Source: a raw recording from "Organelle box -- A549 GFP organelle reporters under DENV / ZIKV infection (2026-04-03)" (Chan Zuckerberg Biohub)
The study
Live A549 human lung adenocarcinoma cells, each well carrying one GFP-tagged organelle marker, were imaged in 3D every 6 h on a spinning-disk confocal, either uninfected (two wells) or infected with dengue or Zika virus. The collection allows one organelle to be compared across these conditions; with this marker there are 16 uninfected, 9 dengue and 9 Zika fields.

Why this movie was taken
It is one uninfected control field, from well A2. Left panel: GFP-tagged NCLN, an endoplasmic reticulum marker, as a maximum projection that may not span the full cell depth, shown with gamma 0.7; the brightest parts can saturate. Right panel: label-free phase of the same field, one plane. No nuclear, membrane or infection channel is shown. Scale 0.352 µm per pixel (stated; GFP is reduced in size for display). There are only 4 frames, at 0, 6, 12 and 18 h after the first frame; in infected wells filming began a few hours after virus was added, and no dose is given. Cells can move, divide or detach unseen between frames. Contrast is fixed; bleaching, drift and focus are uncorrected. Fields of one well may overlap and are not independent replicates.

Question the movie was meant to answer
Without virus, what do the ER marker's distribution and brightness, and the cells' number, shape and arrangement, look like over 18 h, as a baseline for the infected wells?

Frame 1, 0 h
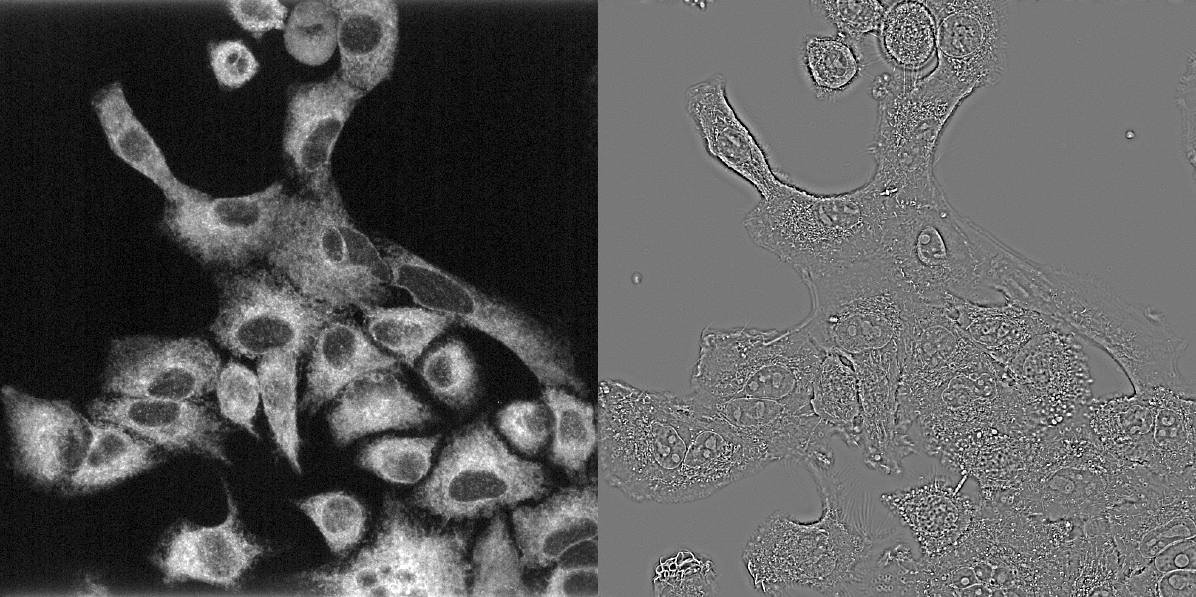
These A549 lung adenocarcinoma cells carry GFP on NCLN (nicalin), an ER membrane protein. In other work, nicalin partners with TMEM147 and NOMO at ribosome-bound translocons that help insert multi-spanning membrane proteins. The ER is one continuous membrane, running from the nuclear envelope through dense perinuclear sheets to thin peripheral tubules. Dengue and Zika translate their polyprotein on this membrane and fold it into replication compartments, so this uninfected field sets how much ER rearrangement, cell loss and shape change occurs without virus.

At the start the ER looks intact in most cells: NCLN outlines the nuclear envelope, is densest around the nucleus and thins to a lacy network at the edges, while nuclei stay comparatively dark. Brightness differs modestly between cells, partly because compact cells are thicker than spread ones. The roughly 30 cells form a subconfluent, connected sheet with open substrate to spread into. Shapes range from polygonal to spindle-like, and one stretched cell along the margin has a very large, elongated nucleus, probably polyploid. Near the top, a round cell with diffuse NCLN and no clear nuclear rim may be in mitosis, or detaching. A blistered body at the lower edge, nearly lacking NCLN, is probably a dead cell, so uninfected cultures also contain some death.

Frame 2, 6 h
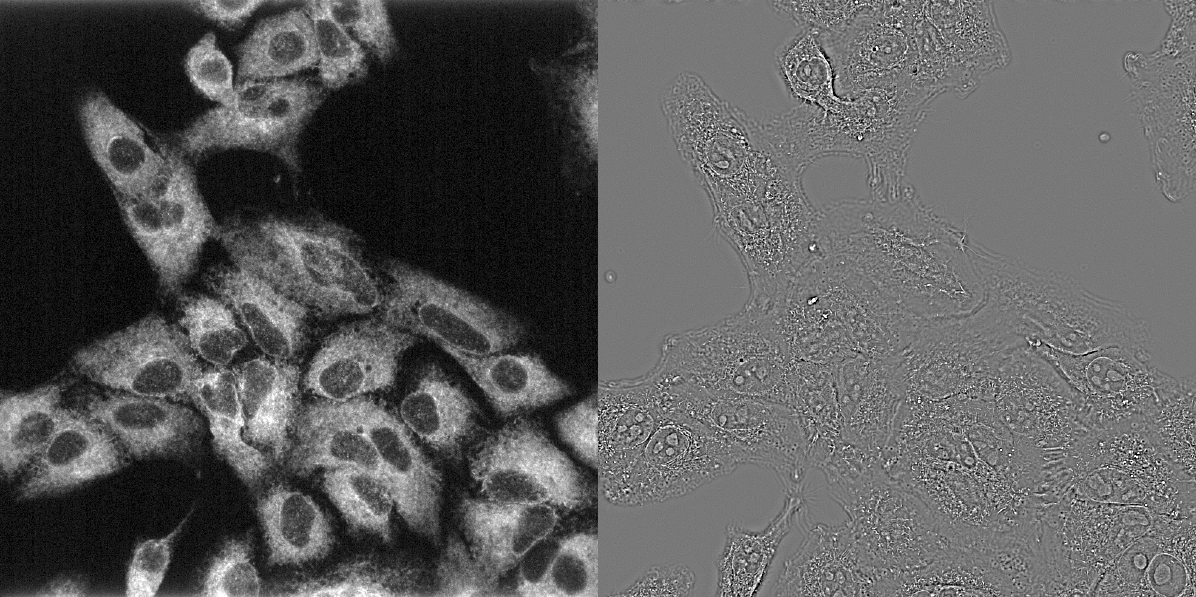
The uninfected cells keep spreading and crawling over these 6 h while their ER stays organised as before. NCLN still marks nuclear rims, dense perinuclear ER and lacy edges, without new bright clumps. As cells cover more of the substrate, from about 46 to 52% of the field, the average NCLN signal over them falls by about 7%. In the central cluster, compact and spindle-shaped cells have given way to broader ones with more sharply outlined, darker nuclei. They have probably flattened, leaving less ER above and below each nucleus in the projection, although bleaching or focus could contribute to the dimming.

The sheet also remodels. The bridge to the upper group has thinned to a few attachments across a gap, while the two cells on its open side now touch that group from the other side. Near the lower margin, where a broad cell was tethered to the sheet at the start, a slender cell, probably the same one, holds on by a similar fine process, probably a retraction fibre. Two nuclei share what looks like one cytoplasm in the centre, so that cell may be binucleate, though overlap is possible.

Spread cells with clear nuclei now occupy the round cell's position. With the dark bar that cell had across its middle, where condensed chromosomes would exclude ER, this favours mitosis over detachment, but no daughters can be identified across the gap. The blistered body is gone from view, probably washed away.

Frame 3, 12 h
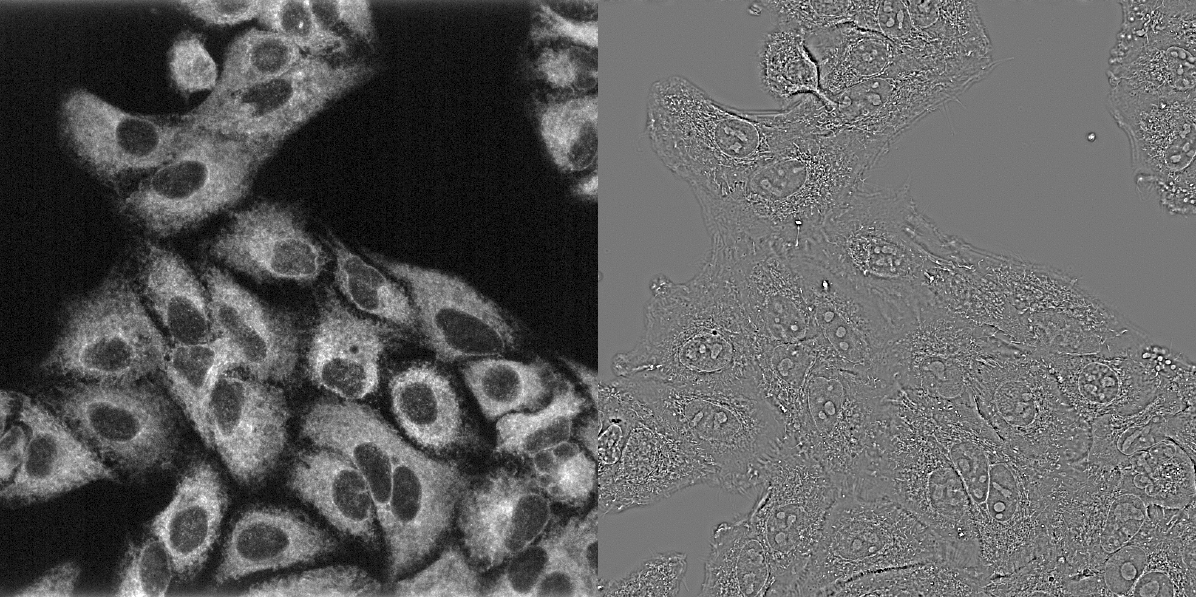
The uninfected sheet keeps rearranging without visible ER disruption: NCLN still marks nuclear rims and reticular cytoplasm. Its average signal over the cells is now about 10% below the start, while the cells cover about 60% of the field. Spreading and thinning would produce this, and so would bleaching. Brighter patches at the crowded right edge may reflect thicker or overlapping cells rather than more marker.

The upper opening has closed, as the two cells beside it have spread and broadened their contact with the upper group, so the earlier gap was temporary remodelling. Across the open substrate a second group of cells has come into view. The field itself has shifted by about 14 µm since the start, but the group's edge has moved in by about 23 µm, so its cells are probably also advancing into the free space. Along the lower margin, two spread cells now lie near where the slender cell was tethered; they may be its daughters or include a neighbour that moved in.

Where NCLN lines crossed one long nuclear outline near the open margin, two cells now have separate nuclei. Two overlapping nuclei were already visible there at 0 h, so these cells most likely slid apart rather than divided. The very large nucleus noted at the start belongs to the cell beside them and is still single, so polyploidy remains possible. The central nuclear pair stays together in one continuous cytoplasm, favouring a binucleate cell. In the upper group, one compact cell has lost its clear nuclear outline without shrinking; it may be entering mitosis, or its ER may simply lie over the nucleus.

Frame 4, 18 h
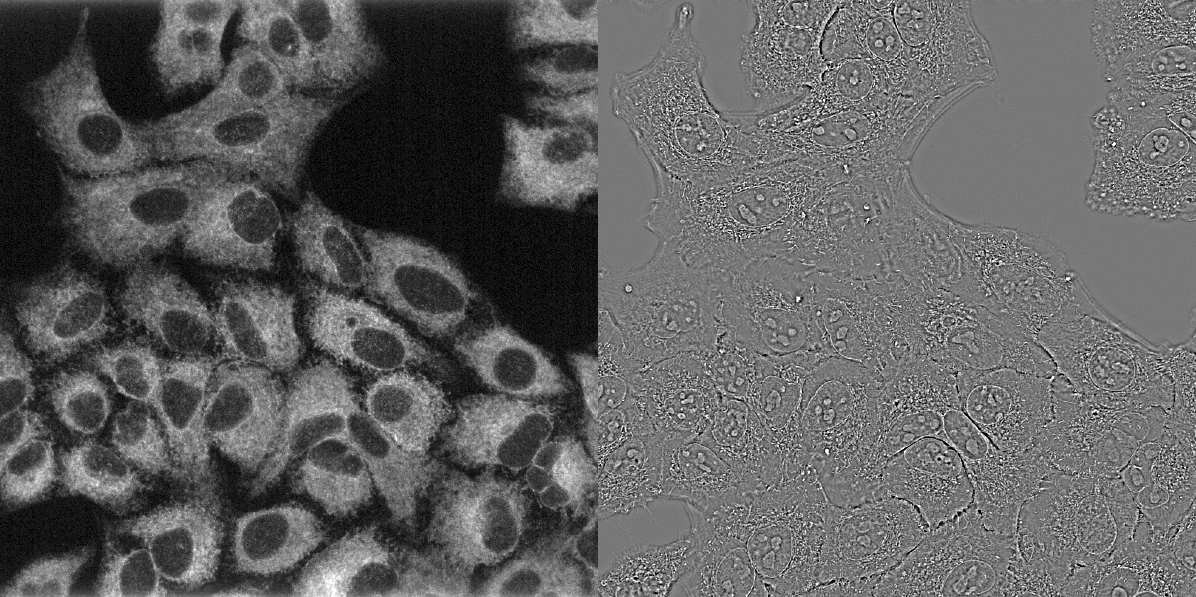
The uninfected sheet is becoming denser while its ER stays organised: NCLN still outlines nuclei and fills reticular cytoplasm, with no sustained clumping. The marker does dim. Average signal over the cells is now 16–19% below the start, while cell cover has grown from about 46 to 71% of the field. Thinner, spread cells and bleaching could each contribute, so dimming of this size alone would not indicate infection.

In the left cluster, several small, compact cells now lie where one broad cell was. Two of them have nuclei of about 70–90 µm², against about 145 µm² for the broad cell. Recent divisions probably contributed, since new daughters start small, but cells may also have entered from the edge and no mitosis was caught. At the compact upper cell's position a spread cell now has a small two-lobed nucleus, much as the compact cell did at 0 h. It has probably just spread again, so detachment is unlikely but division is not shown.

The two central nuclei now lie end to end, bent around a neighbouring small cell. NCLN runs between them with no dark border like those between other cells, so one binucleate cell remains likely, although two closely apposed cells cannot be excluded. At the right edge, one cell keeps several small nuclear lobes, perhaps from an earlier mitotic error, so abnormal nuclei alone would not indicate infection.

Cells along the open space have smooth concave margins, and the upper-left cell is drawn into a long point, suggesting tension between adhesions, probably actomyosin-driven.

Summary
NCLN (nicalin) sits in the ER membrane, and other work places it in ribosome-bound complexes that help make multi-spanning proteins (PMC7505659). Flaviviruses remodel this same membrane, so its healthy layout is the reference. Throughout, NCLN outlines nuclei, is densest around them and thins to a peripheral lattice. The sheet around this stable ER changes much more. At 0 h, about 30 cells form an irregular sheet containing a rounded, probably mitotic cell with an ER-free bar across its middle, and a blistered, probably dead one. By 6 h many cells are broader with clearer nuclei, probably because they flattened, and the bridge to the upper group thins to a few attachments. By 12 h spread cells have closed that gap, and a second group is entering across the open substrate. By 18 h roughly 40 nuclei are visible, and small cells crowd the left cluster. Division probably contributed, but cells also entered the field, partly because the field shifted by about 14 µm in the first 12 h. The open margins end as smooth concave arcs, suggesting tension between adhesions.

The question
Partly answered. All four frames show the baseline ER: nuclear rims, dense perinuclear signal and a lacy periphery, without sustained clumping. Brightness is not constant. Average NCLN signal over the cells falls steadily, by 16–19% over 18 h, while cell cover rises from about 46 to 71% of the field. Three other uninfected fields, one from this well and two from the second, dim by a similar 11–18%, so this decline belongs to the baseline. Spreading and bleaching cannot be separated. Cell number rises from about 30 to 40 (0 versus 18 h), but entry, drift and division cannot be separated. Cells go from mixed compact, spindle and spread shapes to mostly spread or polygonal ones, in a denser sheet that still has open areas (6–18 h). Without cell tracking, a few fields cannot define normal variation or show how infected wells differ; the full set is needed.

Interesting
1. Abnormal nuclei without virus: a right-edge cell has several small, NCLN-rimmed nuclear lobes at 12 and 18 h, a lower-edge cell looks similar at 0 h, and a central cell is probably binucleate from 6 h. Another uninfected field of the same well also has lobed and paired nuclei. Mitotic errors could explain this. I am fairly sure of the shapes, not the cause. A DNA dye with imaging every few minutes would test it.

2. NCLN lines across nuclei: near the open margin, signal crosses what looks like one long nucleus at 6 h. Two overlapping nuclei are visible there at 0 h and lie in separate cells at 12 h, so stacked cells are the likely explanation. This is distinct from the very large nucleus of the cell beside them (about 29 µm long), which stays single throughout and may be polyploid. The existing z-stacks could confirm the overlap, and a DNA dye the ploidy.

3. A round NCLN-poor spot beside a nucleus: probably the same central cell has one, about 3 µm across, at 6, 12 and 18 h, so it is a lasting structure. It could be a vacuole, lipid droplet or micronucleus. The spot is clear, its identity unknown. DNA, lipid and endolysosomal dyes would distinguish these.

